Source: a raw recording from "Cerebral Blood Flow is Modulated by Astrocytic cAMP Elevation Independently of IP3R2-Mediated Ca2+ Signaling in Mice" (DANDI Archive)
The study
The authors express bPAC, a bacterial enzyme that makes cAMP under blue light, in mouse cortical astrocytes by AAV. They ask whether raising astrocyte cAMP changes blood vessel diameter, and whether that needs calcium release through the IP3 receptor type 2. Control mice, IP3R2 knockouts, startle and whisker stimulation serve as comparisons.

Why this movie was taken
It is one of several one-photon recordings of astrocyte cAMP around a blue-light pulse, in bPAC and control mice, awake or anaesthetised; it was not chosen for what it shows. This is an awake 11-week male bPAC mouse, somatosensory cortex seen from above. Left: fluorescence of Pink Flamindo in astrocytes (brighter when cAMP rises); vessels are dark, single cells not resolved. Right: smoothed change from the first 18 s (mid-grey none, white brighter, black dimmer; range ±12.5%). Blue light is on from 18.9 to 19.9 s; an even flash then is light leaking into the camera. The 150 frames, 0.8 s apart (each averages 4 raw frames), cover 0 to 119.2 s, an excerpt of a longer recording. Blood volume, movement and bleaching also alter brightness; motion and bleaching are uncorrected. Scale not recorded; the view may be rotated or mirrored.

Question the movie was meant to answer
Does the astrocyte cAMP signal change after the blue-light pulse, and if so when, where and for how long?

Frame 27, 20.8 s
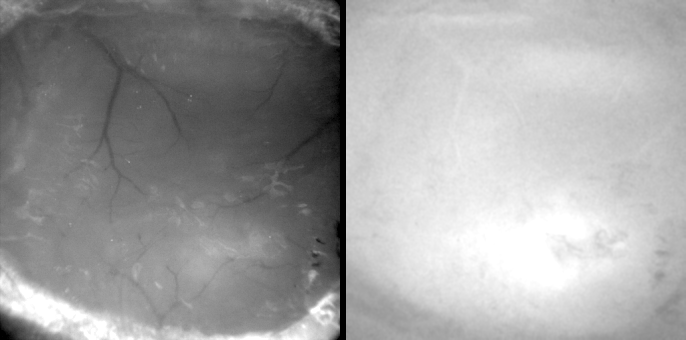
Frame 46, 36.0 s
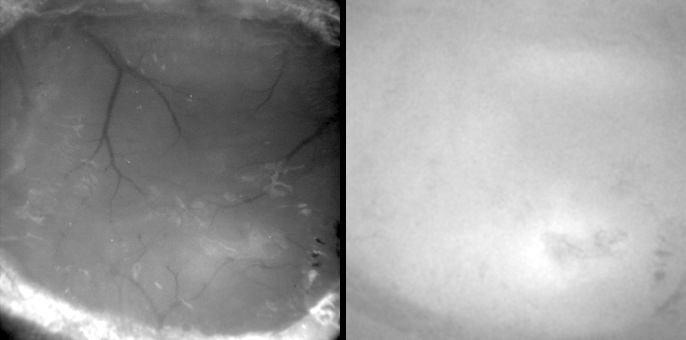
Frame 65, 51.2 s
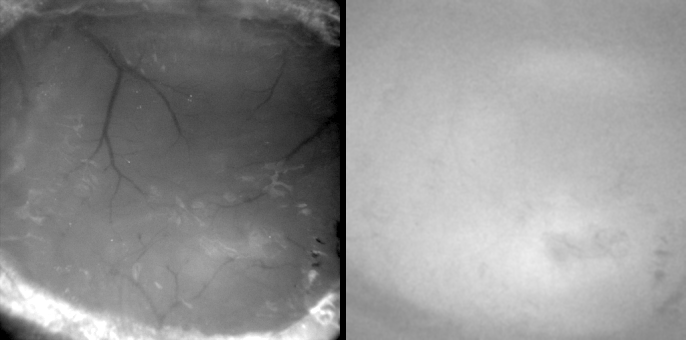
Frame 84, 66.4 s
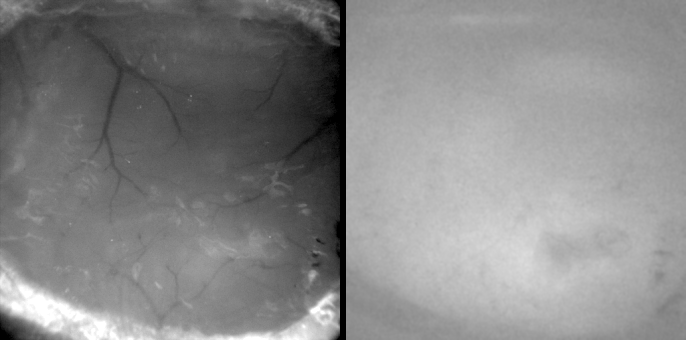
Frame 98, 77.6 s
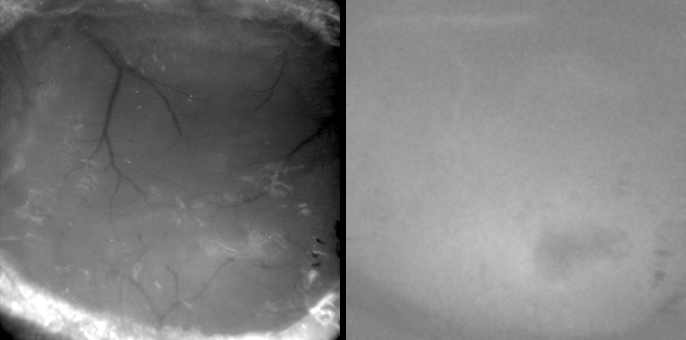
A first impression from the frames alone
The weakly responding island changes form: thin, sharp-edged structure early, then a broader, smooth-edged zone that falls ahead of its surroundings. Frames: at 20.8 to 36 s the low area in the change map is a small notch with thin irregular lines that match the tissue seen in the raw view. From about 66 s it fills in, and by 77.6 to 105.6 s it is a larger, rounded, smooth-bordered area. Its border has moved outward into cortex that was among the brightest at 20.8 s, and the strongest remaining signal now lies beside the island rather than hugging it. Inference: one fixed cause, such as unresponsive glow diluting the sensor, should scale with the signal and keep its outline, so it does not explain the change in form. Two layers may be superimposed: sharp superficial tissue that only dilutes the signal, and a deeper, blurred astrocyte territory where cAMP is cleared faster or bPAC synthesis stops sooner. The zone may coincide with the densest AAV expression, where high bPAC, sensor buffering or induced phosphodiesterase activity could change the kinetics. Local bleaching or a local rise in blood volume are alternatives. Earlier notes record that it fades ahead of its surroundings and recurs in this mouse, but not the change in shape and size.

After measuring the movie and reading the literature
A fixed cortical patch loses cAMP signal early
In one mouse, after a light pulse raises cAMP in brain astrocytes, an oval patch of cortex loses its signal about 10–15 seconds before its neighbours, and it seems to grow in this movie mainly because a fixed, faster-fading zone is uncovered beneath thin surface texture; the cause is untested.

The cause of this finding is untested: there is no cAMP-insensitive or haemoglobin channel, no PDE block and no histology. What is seen is as follows.

In this bPAC mouse a blue pulse raises the astrocyte cAMP signal across the cortex, strongest around irregular bright tissue. The first reader saw a thin dark notch become a broad smooth island. That is real: in the change map the left edge shifts from about 205 to 187 px between 60 and 66 s, and the area in deficit grows from 775 to 4242 px, with none before the pulse. Both image encodings agree and drift is at most 0.05 px. Averaging and resizing are too fine to make it; clipping of the right panel hides some early contrast, so the left panel was measured.

The territory itself does not spread in this movie. Divided by its early response, the edge stays at 182-189 px from 56 to 104 s for three row bands and three references. One fixed smooth component explains 88% of what an overall signal leaves. The zone's left part starts as high as its neighbour (11.9 vs 11.4%) but has a half-decay near 48 rather than 62 s. None of 134 same-sized patches elsewhere falls so early. So a sharp surface layer dilutes the signal first, and a faster-fading zone is unmasked later: the reader's two layers hold, the moving border does not.

Earlier fall at this site occurs in 3 of 3 recordings of this one mouse, strongly in the two awake ones and weakly under anaesthesia. Growth occurs in 2 of these 3: in recording 221 the dark area does not grow and its normalised edge is unstable. Neither of two other bPAC mice shows the oval, though patches near their field edges lag or lead as much as in 221. The one control shows only a 0.3% slow dip.

Bleaching is unlikely, because the deficit later shrinks, and so is uneven light. Blood volume stays open: in 222 an added linear loss fits best. Sensor pH is also open. Less stored cAMP and faster breakdown cannot be told apart, as shift and stretch fit alike. An injection or damage site with gliosis is plausible but undocumented, and PDE4 feedback is weakened because strong responses tend to last longer.

The source paper could not be opened. The nearest opened result is faster regional cAMP decay with equal peaks in female mouse hearts. What is left as new is one cortical patch in one animal. A PDE inhibitor, histology and a cAMP-insensitive red channel would test it.

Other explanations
Unresponsive glow alone: explains the early texture but scales with signal; the zone survives amplitude normalisation. Rejected as sole cause in the main movie.
Moving front: the normalised edge is still in the main movie. About 0.05 there; not excluded in 221.
Local bleaching: no zone-specific pre-pulse slope; the 5th-percentile deficit peaks at -2.3% at 76 s and shrinks to -1.3% at 114 s, whereas bleaching would accumulate. About 0.05.
Local blood volume: could give a reversible dimming of about 2%. In recording 222 scale plus linear loss even fits best (rms 0.60 vs 0.86 stretch, 0.94 shift), though motion and overall drift confound it. Against: smooth outline, no zone-specific vessel/texture change, and only a 0.3% slow dip at a similar place in the control. cAMP-driven dilation would be absent from controls, so it remains open. About 0.2.
Sensor pH: Pink Flamindo is pH-sensitive; untested. About 0.1.
Less blue light: frame-25 leak is about 27% of baseline inside and beside; only a proxy. About 0.05.
Sensor buffering in dense expression: expected to prolong the signal; unlikely alone.
High bPAC with PKA-PDE4 feedback: possible, but amplitude and half-time correlate positively over the field (rho 0.42, 0.65, 0.72 in this mouse), so strong response does not generally mean fast decay.

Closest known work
Nearest, PMC9858506 (opened passages): whole-heart cAMP imaging, equal peak but faster cAMP decay in the apex of female hearts, tied to higher PDE activity. Same: regional decay difference without a peak difference. Differs: heart, noradrenaline, FRET sensor, mechanism tested. Left as new: a discrete fast-ending patch in cortical astrocytes after light-made cAMP, in one mouse.
PMC5544736 (opened passages): Pink Flamindo, Kd 7.2 uM, pH-sensitive, used with a photoactivated cyclase and in cortical astrocytes in vivo; no decay map in the passages read.
PMC4763502 (opened passages): PKA raises PDE4 activity about 2-fold in neurons; possible mechanism only.
PMC10944330 (opened passages): gliosis near AAV injection sites, related to expression; no cAMP.
PMC12554215 (abstract only): photoactivated cyclase in cortical astrocytes; no decay mapping in the abstract.

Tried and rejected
Outward-moving border: rejected for the main movie; undecided in 221. 
Data preparation: 4-frame averaging (0.8 s), resizing and smoothing act equally everywhere and are far finer than a 10-15 s, 100-px effect; the excerpt (raw frames 231-830 of 1600) hides final recovery but cannot create the zone. Right-panel clipping at +12.5% does hide part of the early contrast, so the left panel was used; both encodings agree where unclipped (main, 78 s: island 3.58/3.57, beside 6.01/5.99%). Drift is at most 0.05 px in the main movie; 222 moves up to 7 px and was registered.
'Strongest responding tissue decays first': not supported (positive rho in this mouse; 0.21 and 0.11 in the other bPAC mice). Shorter half-times near bright marks in those mice (47 vs 51 s, 50 vs 56 s) used marks chosen after viewing and lie near field edges.
Shift versus stretch: not separable. Half-contrast area of the normalised zone: unreliable before about 64 s and in 221/222.

